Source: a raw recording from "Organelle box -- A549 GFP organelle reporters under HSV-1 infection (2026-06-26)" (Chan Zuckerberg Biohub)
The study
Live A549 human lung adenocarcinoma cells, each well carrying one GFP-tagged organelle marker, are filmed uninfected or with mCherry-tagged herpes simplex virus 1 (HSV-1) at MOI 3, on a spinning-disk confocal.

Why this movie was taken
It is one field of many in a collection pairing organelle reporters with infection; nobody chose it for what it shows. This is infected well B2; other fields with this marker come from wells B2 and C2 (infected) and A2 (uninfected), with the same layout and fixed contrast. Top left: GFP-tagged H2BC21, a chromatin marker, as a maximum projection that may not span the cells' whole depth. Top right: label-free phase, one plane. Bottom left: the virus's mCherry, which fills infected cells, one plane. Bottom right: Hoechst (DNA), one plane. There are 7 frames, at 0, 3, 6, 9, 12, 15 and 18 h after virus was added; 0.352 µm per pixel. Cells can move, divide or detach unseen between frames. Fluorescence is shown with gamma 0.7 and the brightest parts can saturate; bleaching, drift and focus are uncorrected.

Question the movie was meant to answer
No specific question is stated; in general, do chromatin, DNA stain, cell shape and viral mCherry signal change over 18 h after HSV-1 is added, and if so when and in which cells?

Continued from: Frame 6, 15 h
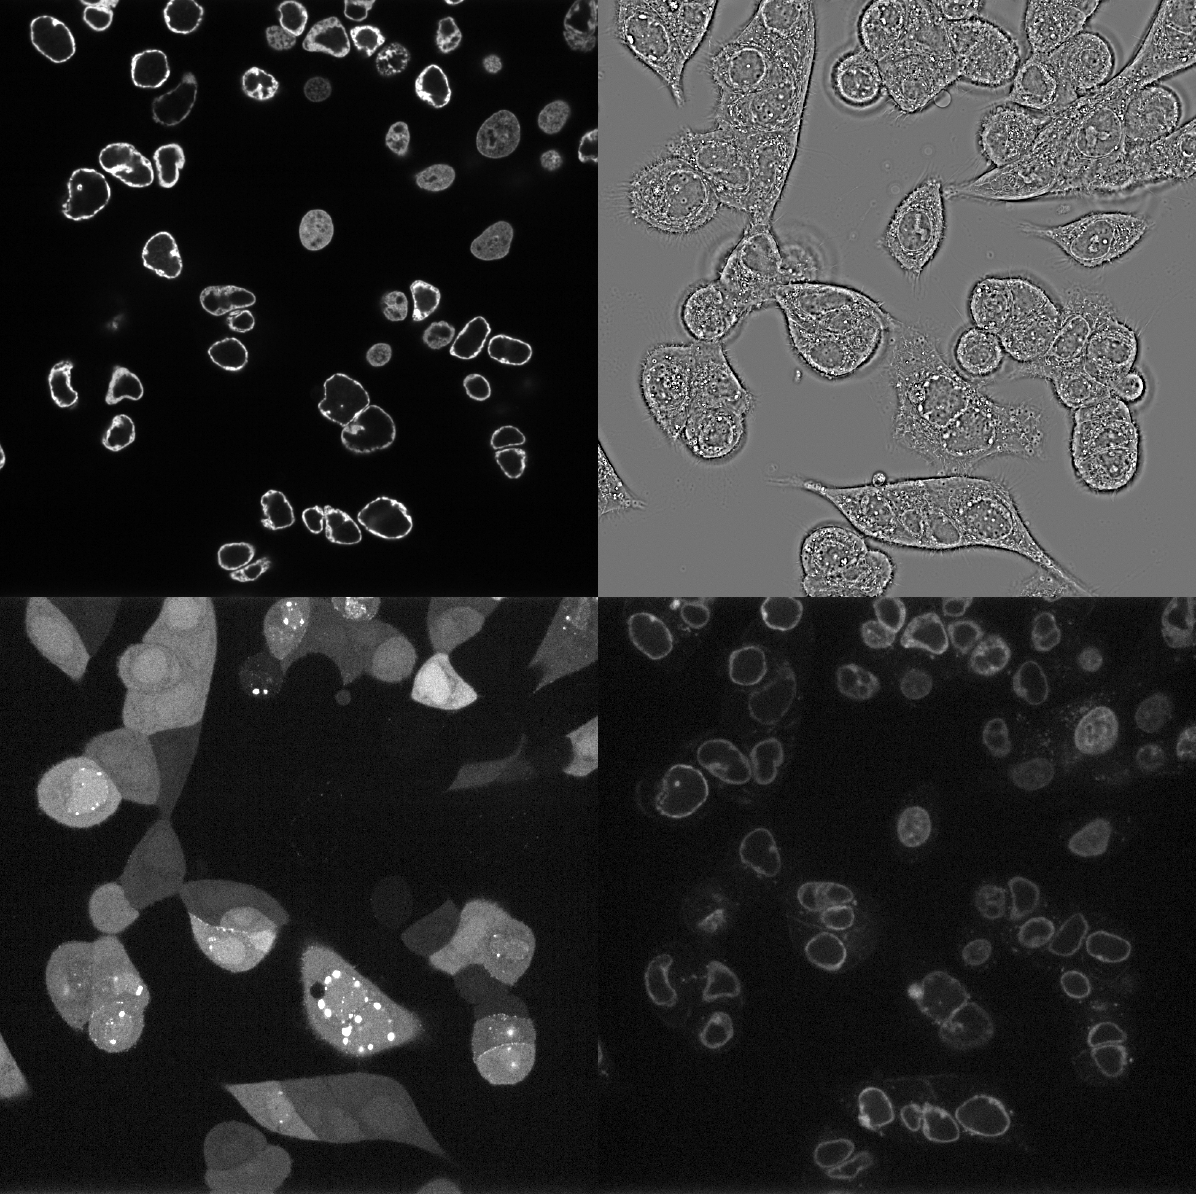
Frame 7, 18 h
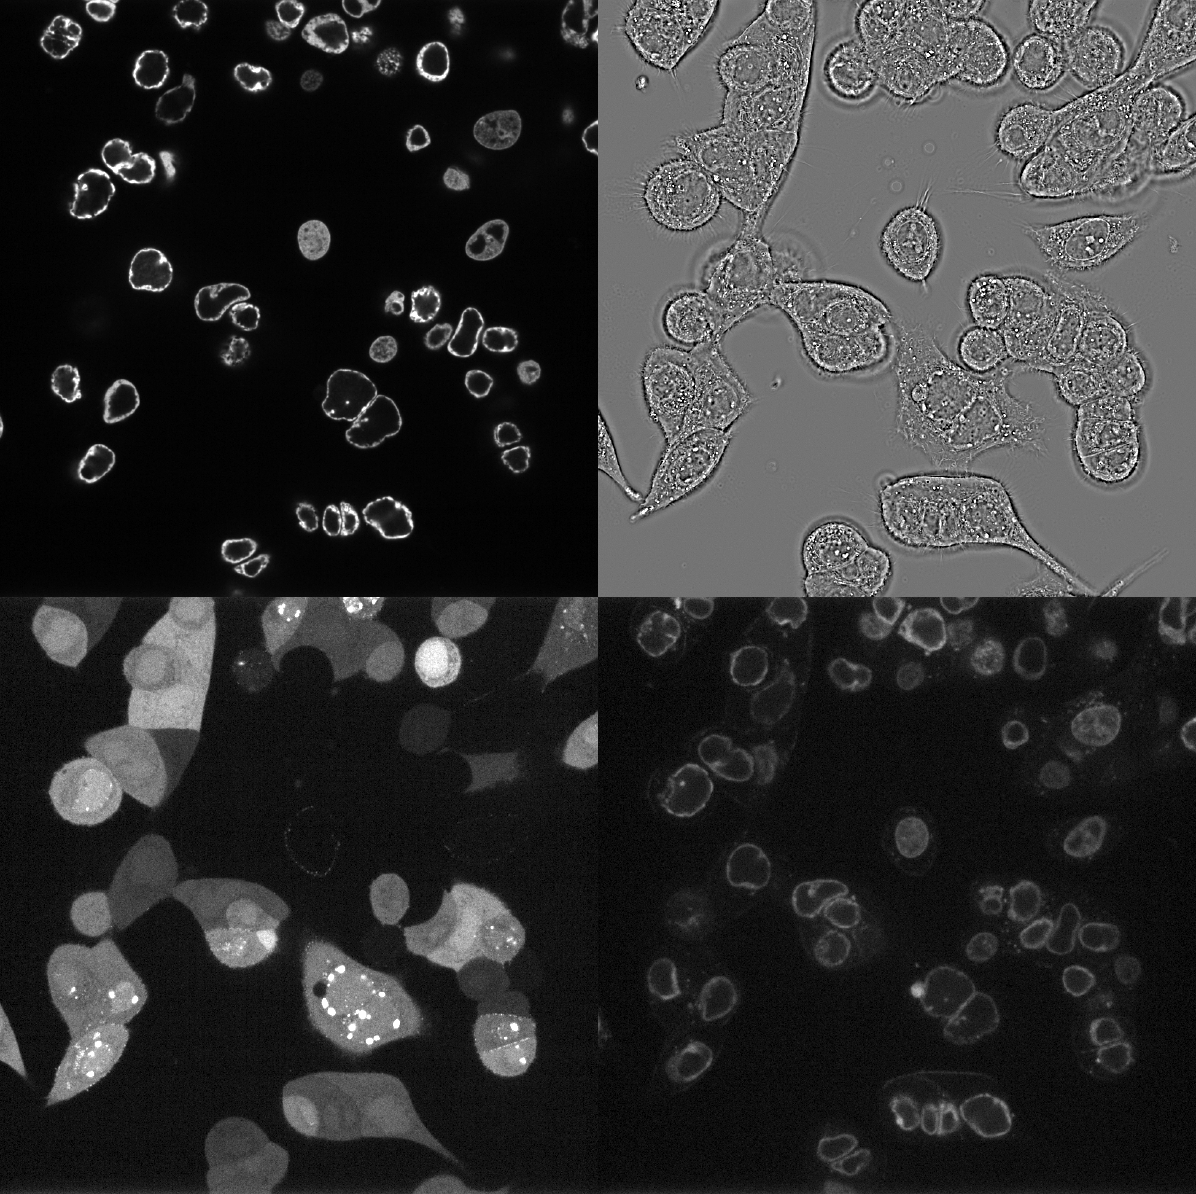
By 18 h infection has reached most of the field, and late entrants still remodel chromatin before they make visible mCherry. The isolated cell below the right-hand upper group, even until now, has gained dark H2BC21 chambers split by a bar. Hoechst matches, yet its cytoplasm remains mCherry-negative, so replication compartments are probably just forming. mCherry dots had marked this cell's outline at 15 h, as expected if surface virus came before its visible infection. In the right-hand island, a cell with mottled chromatin at 15 h has brightened more than tenfold in mCherry as its chromatin broke into clumps, whereas the shell nucleus beside it still sits in a nearly mCherry-free cell.

The lone former spindle cell keeps even chromatin but has rounded, and the mCherry dots on its outline have become denser. They may be virus particles or debris from neighbours stuck to its surface; this is not evidence of productive infection. A few other nuclei, including a large one at upper right, also stay even.

Contraction is not a one-way end state: a rounded, mCherry-positive cell at lower left has stretched out again, with more puncta, while the lower-edge group has drawn together. Many hollow nuclei show beaded rims. The fragmented nucleus has lost detectable H2BC21, leaving a Hoechst haze, yet most infected cells remain intact.

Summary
HSV-1 replicates in the host nucleus and appears to rebuild it from inside. At 0 h these A549 cells are flat and in interphase, with H2BC21 in a fine mesh. By 3 h one cell has faint mCherry and chromatin pushed into a rim around two dark chambers, probably viral replication compartments, and cells across the field begin to contract. By 6 h about a dozen nuclei have chambers and islands have loosened. At 9 h mCherry fills many cells, two neighbouring infected cells appear to have fused into one with two nuclei, and some nuclei swell into thin H2BC21 shells, as expected if compartments merge [PMC6832731]. From 12 to 18 h, laggards follow the same path and early cells gain mCherry and puncta. By 18 h most nuclei are hollow, many with beaded rims, yet most infected cells stay intact. One nucleus fragments and loses its H2BC21 signal. A few cells keep even chromatin. Such asynchrony is usual: mCherry onset in other HSV-1-infected cells varied by over 3 h even at MOI 5 [PMC5671993].

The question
This movie answers it clearly for chromatin, and partly for shape and timing. H2BC21 and Hoechst both move to the nuclear edge, first in one cell at 3 h, then in scattered cells at 6 h, much of the field at 9 h, and most by 18 h. mCherry rises in many of these cells but often becomes visible after remodelling; one nucleus becomes a full shell by 15 h with no detectable mCherry. Detection limits and the single plane could exaggerate that lag. Cell cover falls from about 84% to 61%, with some cells rounding early, others staying flat while nuclei swell, and one re-spreading. Uninfected fields (well A2) show no shells and no mCherry rise; their cells spread toward confluence and keep dividing, whereas no clear mitosis appears here after 6 h. Median H2BC21 signal per nucleus falls by about 40%, more than in those fields; HSV-1 is known to mobilise H2B [PMC3795045], but a projection that misses the top and bottom of a hollow nucleus would also lower it. Fields of one well are not independent, and 3 h gaps break some cell tracks.

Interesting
1. The lone former spindle cell keeps even chromatin through 18 h, while mCherry dots appear along its outline at 15 h and become denser. A second isolated cell carried such dots at 15 h and had chambers by 18 h. Surface virus before visible infection is plausible; confidence is moderate that the lone cell is not yet productively infected, low on the dots' identity. Capsid and ICP4 staining, plus longer filming, would test it.

2. The central cell seems to arise by fusion: two separate mCherry-positive cells at 6 h become one continuous body with abutting nuclei at 9 h, and stay so. Confidence is fairly high. A Hoechst-bright remnant also matches a round, mCherry-free hole in it, so one partner may earlier have engulfed a dead neighbour. A membrane marker, z-stacks and shorter intervals would decide both.

3. mCherry puncta become large and numerous in this fused cell by 12 h, but stay fewer in most other bright cells. They could be viral assemblies, aggregates or lysosomal mCherry. I am sure they enlarge, but not what they are. Capsid, glycoprotein and lysosome staining, with an untagged-mCherry control, would separate these.

